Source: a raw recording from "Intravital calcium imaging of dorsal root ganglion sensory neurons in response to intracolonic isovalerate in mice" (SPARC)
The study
The authors image sensory neurons in the intact L6 dorsal root ganglion of living, isoflurane-anaesthetised NaV1.8-GCaMP6s mice (10-30 weeks old, both sexes). The ganglion is exposed by laminectomy, the spine is held in a stereotactic frame, and isovalerate (200 µM) is given into the colon through a rectal catheter. A separate group receives the 5-HT3 receptor antagonist alosetron 10 minutes beforehand.

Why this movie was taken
It is one of many recordings collected to compare neuronal activity at baseline and after isovalerate, with or without alosetron. This mouse is in the isovalerate enema group. Grey is GCaMP6s in NaV1.8 neurons (brighter when calcium rises). Single confocal view, 433 frames over about 439 s (about 1 per second), 1.66 µm per pixel, so the field is about 850 µm wide. The enema time and the protocol step covered by this file are not recorded; it may be baseline, enema or both. Images are lightly smoothed, gamma 0.7, with one contrast for the whole movie; movement is not corrected, so shifts can mimic brightness changes. The recording was not selected for its content.

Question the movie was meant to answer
Does calcium activity in L6 sensory neurons change during the recording, and if so in which cells and when?

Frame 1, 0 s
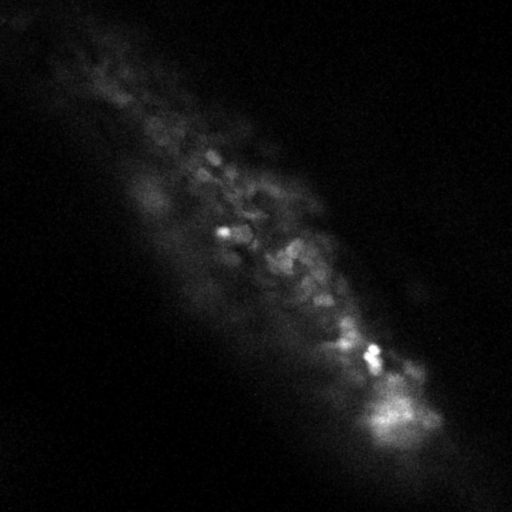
The L6 dorsal root ganglion houses the cell bodies of sensory neurons, each sending one axon branch to the periphery and one to the spinal cord. Only some of them serve the colon; others supply skin, muscle and other pelvic organs. NaV1.8 marks mainly nociceptors, and their spikes open voltage-gated calcium channels in the soma, so GCaMP6s reports firing as a brightening that takes seconds to fade. In other work, isovalerate, a bacterial metabolite, excites enterochromaffin cells, whose serotonin activates 5-HT3 receptors on mucosal afferent endings. The experiment asks whether that gut signal reaches these somata.

At this moment most neurons look quiet: packed along the ganglion, they carry only dim GCaMP6s signal, as expected at low resting calcium. A few stand out, notably a tight group of two or three small somata toward one end, and a single soma about 20 µm across beside a larger, dimmer neighbour. These may be firing spontaneously, but high indicator expression or calcium overload after surgical injury would look the same in one frame. The broad glow beyond the bright group is probably out-of-focus neurons piled in depth. Only a rise and decay over time will identify activity.

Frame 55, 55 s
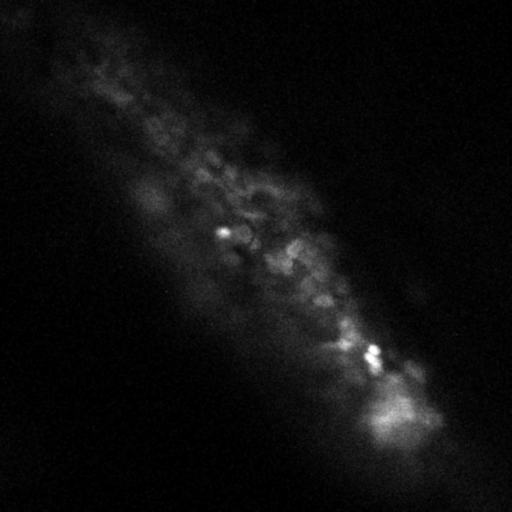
Two neurons fire repeatedly while the rest of the ganglion stays near rest. A soma in the middle of the ganglion, about 20 µm across and beside a steady oval neuron, roughly doubles its GCaMP6s signal at 18 s, is near baseline by 27 s and rises again at about 32 s. Its neighbours hold steady, and tissue movement would have shifted them too, so calcium entering during spike bursts and then being pumped out or buffered fits better. A second soma, further along toward the dim end, is bright at 0 s, fades by 9 s and then flares again at about 11, 33 and 50 s. The fade was therefore the end of one burst in a cell that fires every 10-20 s.

The tight bright group and the bright single soma barely change over 55 s. This weakens the idea that they were firing in discrete bursts and favours high indicator expression or sustained high calcium, though steady firing is not excluded.

The two active cells overlap near 32 s but otherwise keep their own timing, which looks more like independent spontaneous or sensory firing than a shared colonic drive. The enema time is unknown.

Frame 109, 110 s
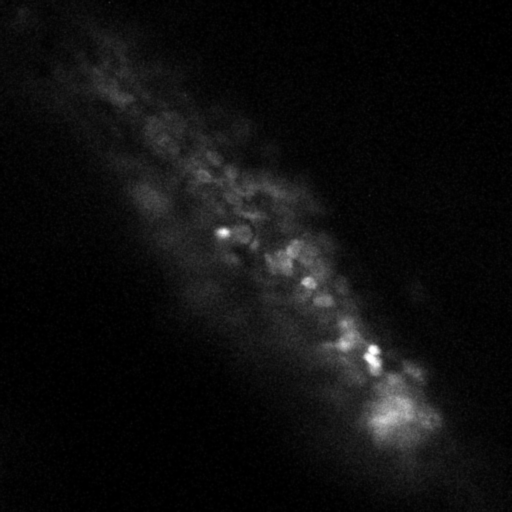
The ganglion now shows a synchronous burst: between about 70 and 74 s at least eleven NaV1.8 neurons begin to rise within some 3-4 s of each other. They are scattered over nearly 700 µm of the ganglion, many tens of micrometres apart, among cells that stay quiet. The strongest is the large, dim neighbour of the steadily bright soma, whose signal rises about fourfold. The flare is strongest in one part of its outline, so a smaller overlapping neuron could be the source. A dim soma beside this pair and a deeper one farther along more than double. Most have lost over half the rise by 80-83 s, as calcium is cleared, but several rise again at about 82-91 s. The steady bright soma and the oval neuron do not change, so movement is an unlikely cause.

So many distant somata starting together is hard to explain by chance or local coupling. A shared peripheral event, such as distension or contraction of a pelvic organ, or a touch or muscle stimulus, probably drove them; nothing here identifies which.

The mid-ganglion soma that burst at 18 s takes no part. It fires on its own schedule at 63 s and in a longer train at about 102-111 s. The repeatedly firing soma toward the dim end also bursts near 68, 83 and 97 s, then stops.

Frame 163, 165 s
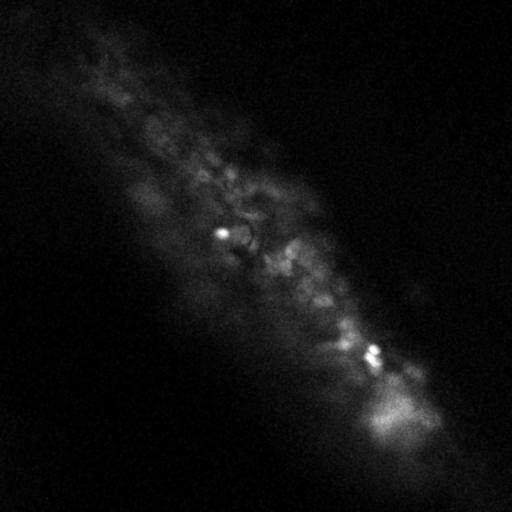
The ganglion falls back from the synchronous burst to scattered activity, but it is not silent. The mid-ganglion neuron firing at 110 s clears most of its calcium by about 119 s, then fires again weakly at 125 s and clearly at 139 s, while its oval neighbour stays equally bright. Its firing is intermittent rather than sustained.

A few of the dim cells recruited at 70-91 s, toward the dim end, rise together again at about 113 and 130 s, and two of them again near 154 s. The rises are small, but the same cells return together, which favours a shared input or a common target over chance.

The dim soma beside the steadily bright one rises by about 60% at 146-147 s and settles by 155 s. Its large neighbour, which flared with it at 73 s, stays quiet this time, and that weakens fixed coupling between them. A small, dim soma at the ganglion's edge then rises more than twofold from about 154 to 163 s, together with a second soma toward the dim end. These two are discrete while steady cells hold still, so firing fits better than focus shifts.

Small groups of co-active neurons fit recurring peripheral input, but nothing identifies the organ.

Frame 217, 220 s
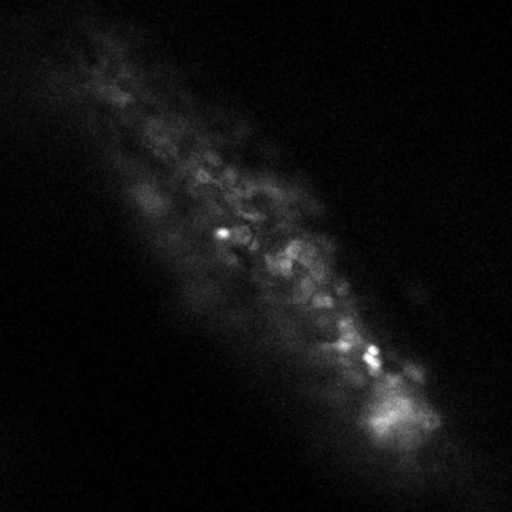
The ganglion keeps firing sparsely from 165 to 220 s, now one or two neurons at a time and with no synchronous burst. A soma next to the tight bright group roughly doubles its GCaMP6s signal at 166-173 s. A cell near the dim end flares at about 197 s. The soma that burst repeatedly before 100 s is active again after a long, nearly silent gap, rising about 2.5-fold between 201 and 207 s. A soma in the cluster between the steadily bright pair and the oval neuron brightens by about a third from 204 s and again near 216 s. Each rises within a few seconds and decays over several more while its neighbours hold still, as expected for short spike bursts and calcium clearance.

Most NaV1.8 somata keep their dim resting signal, which fits nociceptors that fire little without a strong stimulus, here also under isoflurane. Different cells taking turns suggests independent spontaneous firing or small local peripheral inputs more than one shared drive.

The tight bright group and the bright single soma still show no burst-like change, further favouring high indicator expression or chronically raised calcium. Without the enema time, this cannot separate baseline from a weak or delayed isovalerate effect.

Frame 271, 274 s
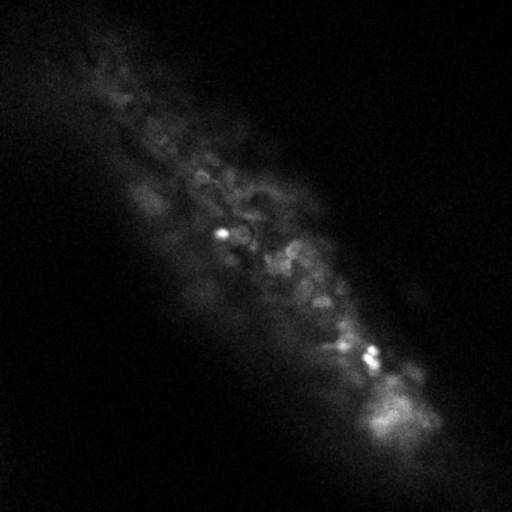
Several neurons fire close together around 230-240 s, after which the ganglion is quiet to 274 s. The small soma at the ganglion's edge, beside the steady oval neuron, rises from about 228 s to a peak near 234 s, some 80% above rest, and sinks back by 247-256 s. The oval neuron holds the same brightness throughout, so a focus drift does not explain the fade; a spike train of some 10-15 s does.

At about 235-238 s at least three other cells rise more weakly, among them dim cells toward the dim end that also rose together at 73-91 and 113-131 s, and one beside the bright end of the ganglion that took part in the 73 s burst. Some members of that earlier group have therefore fired again together, which keeps a recurring shared input plausible. The large neighbour of the steadily bright soma, the strongest cell at 73 s, does not join.

The resting signal shows no ganglion-wide rise. If isovalerate was already in the colon, it is not driving strong, sustained firing in the neurons in focus here; if it was not, this is a low baseline with occasional grouped firing.

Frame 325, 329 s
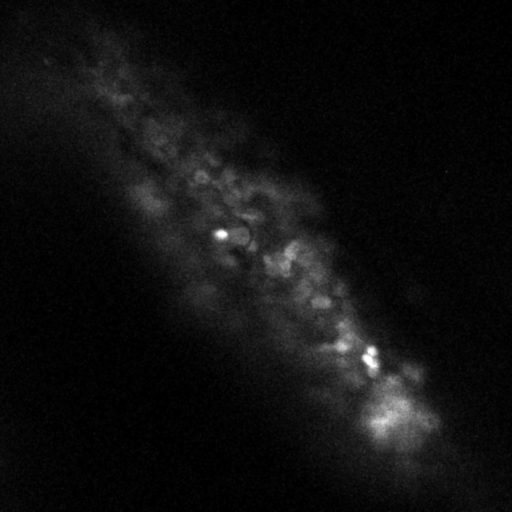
The ganglion shows only small events from 274 to 329 s, none approaching the 73 s burst. The small soma at the ganglion's edge, beside the steady oval neuron, rises by about half from 305 to 313 s, with lesser rises near 318 and 327 s, while the oval neuron hardly changes. This is the cell that fired around 234 s, and its recurrence now favours intermittent firing over focus drift.

A soma in the cluster between the steadily bright pair and the oval neuron brightens by about a fifth near 305 s and again around 328 s, each time close to a rise in the edge cell. That could be a shared input or chance. The soma next to the tight bright group that fired at 168 s gives a small rise near 301 s, and a dim cell toward the dim end rises briefly at about 317 s.

A faint, diffuse patch beside the broad glow at 284 s is largely gone by 293 s, perhaps a brief burst in a neuron below the focal plane.

A few weak, recurring cells do not make a recruited population. The resting signal elsewhere gives no sign of an isovalerate response in the neurons in focus, nor does it show whether the enema has been given.

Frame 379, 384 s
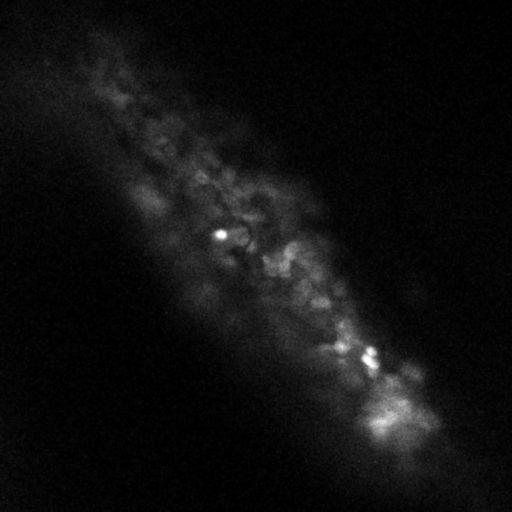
Two neurons fire clearly, and they overlap. The small soma at the ganglion's edge, beside the steady oval neuron, gives a small rise at 334 s and then a long one, from about 356 to 370 s, that nearly doubles its signal before it returns toward rest by 375 s. The oval neuron hardly changes, so a spike train keeping calcium raised for some 15 s fits better than focus drift. This cell has now been active around 234, 307 and 361 s, with smaller rises in between, so intermittent firing is well supported.

In the cluster of somata closer to the steadily bright cell, one brightens by about 40% at 361-367 s and weakly again at 378 s. It also rose with the edge cell near 305 and 328 s. Shared peripheral input would explain this, but neither cell follows the other every time, so chance is not excluded.

The other neurons, including the strong responders at 73 s, stay near rest. Two overlapping cells do not amount to a recruited isovalerate response, and nothing shows that either serves the colon.

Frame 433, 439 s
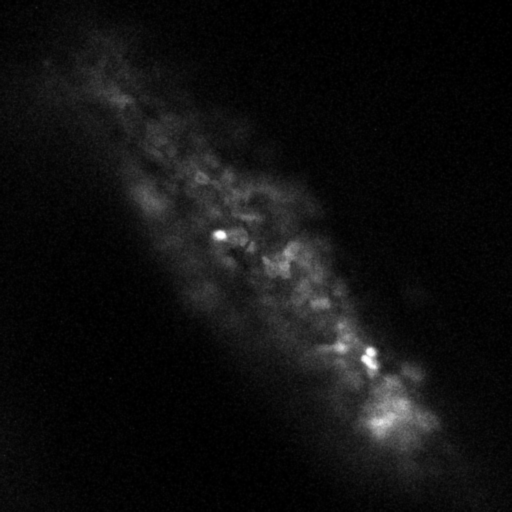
Firing picks up again in a handful of neurons. The small edge neuron beside the steady oval cell, about 15-20 µm across, doubles its signal at 418-423 s and has returned almost to rest by 430 s, while the oval cell and the steadily bright soma hold still. The soma toward the dim end that burst repeatedly in the first 100 s starts another run, with peaks at about 397, 405, 410 and 416 s. The soma next to the tight bright group fires near 388, 394 and 407-411 s, and a dim, deeper cell rises at about 393 s. They are not synchronous, so separate spontaneous or peripheral drives fit better than one shared event.

One part of the tight bright group also brightens over about 412-425 s and stays up. This may be a sustained calcium rise, but the group is close to the top of the display range, so the reading is weak.

The edge neuron's main events, near 234, 307, 361 and 420 s, lie roughly 50-75 s apart, with smaller rises between, so a slow rhythm is possible but not shown.

Over the recording, the one recruited population was the synchronous burst at 70-74 s; later activity came from scattered cells or small groups. Without the enema time, neither can be assigned to isovalerate.

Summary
The L6 ganglion holds somata of sensory neurons supplying colon, other pelvic organs, skin and muscle; colorectal neurons are reported to be under 10% of its cells (PMC6513768). Spikes reaching a soma open calcium channels, so GCaMP6s brightens, then fades as calcium is buffered and pumped out. Here most NaV1.8 neurons stayed near rest, but about two dozen fired at least once. Early on, two cells burst repeatedly: a mid-ganglion soma (18, 32, 63, 102-113 and 139 s) and one toward the dim end (every 10-20 s up to about 100 s). Between 70 and 74 s at least eleven neurons, scattered over nearly 700 µm, began to rise almost together; several fired again at 82-91 s, and a small subset near 113, 130 and 154 s. Later activity was sparser: single cells at 154-168, 197 and 201-216 s, a small group at 228-240 s, an edge neuron also near 307, 361 and 420 s, and renewed bursts in two other cells at 388-416 s. A tight bright group and one single soma stayed bright, changing only slowly for most of the recording, suggesting high indicator expression or chronically raised calcium. Resting signal did not rise across the ganglion.

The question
The movie answers this largely. Calcium activity does change: mostly in scattered individual cells, and once in a synchronous group. New events were commonest at 55-110 s, dominated by the burst at 70-74 s in the large neighbour of the steadily bright soma and at least ten others. They then declined to a few cells per minute, with a small increase after 384 s. Steady neighbours and the absence of any jump in tissue position argue against movement. In recordings from two other mice, one given isovalerate and one alosetron plus isovalerate, no more than four neurons rose at once, so such a burst is not routine. Without the enema time, neither the burst nor the later firing can be assigned to baseline, the mechanical effect of filling the colon, or isovalerate. Out-of-focus cells could be missed.

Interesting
1. At least eleven distant neurons start within 3-4 s at 70-74 s, far more than independently timed events would give. A shared peripheral event, such as filling or contraction of colon or bladder, or a touch or muscle stimulus, is the likeliest reading. Their spacing, and the 146 s rise of one without its large neighbour, argue against local coupling, and satellite glia in naïve mice are reported not to respond time-locked to neuronal firing (PMC11024818). Confidence is high that they rise together, low about the cause. Logged enema times with organ pressure, then nerve block, would test it; carbenoxolone could test coupling, but it is nonselective (PMC9330736).

2. Firing patterns differ by cell. The soma toward the dim end bursts every 10-20 s, is almost silent for about 100 s, fires once at 204 s and resumes at 396 s. The edge neuron has main events 50-75 s apart from about 234 s, with smaller ones between. Intrinsic rhythms or recurring organ contractions could explain both. Confidence is low for true periodicity; longer recordings with organ pressure would separate these.

3. The persistently bright single soma looks evenly filled, whereas its dimmer neighbour has a dark centre, probably its nucleus. Indicator filling the nucleus could mark stressed or over-expressing neurons. The tight group is too close to the display limit to judge. Confidence is low at this resolution. Higher magnification, a nuclear dye and injury markers such as ATF3 would test this.

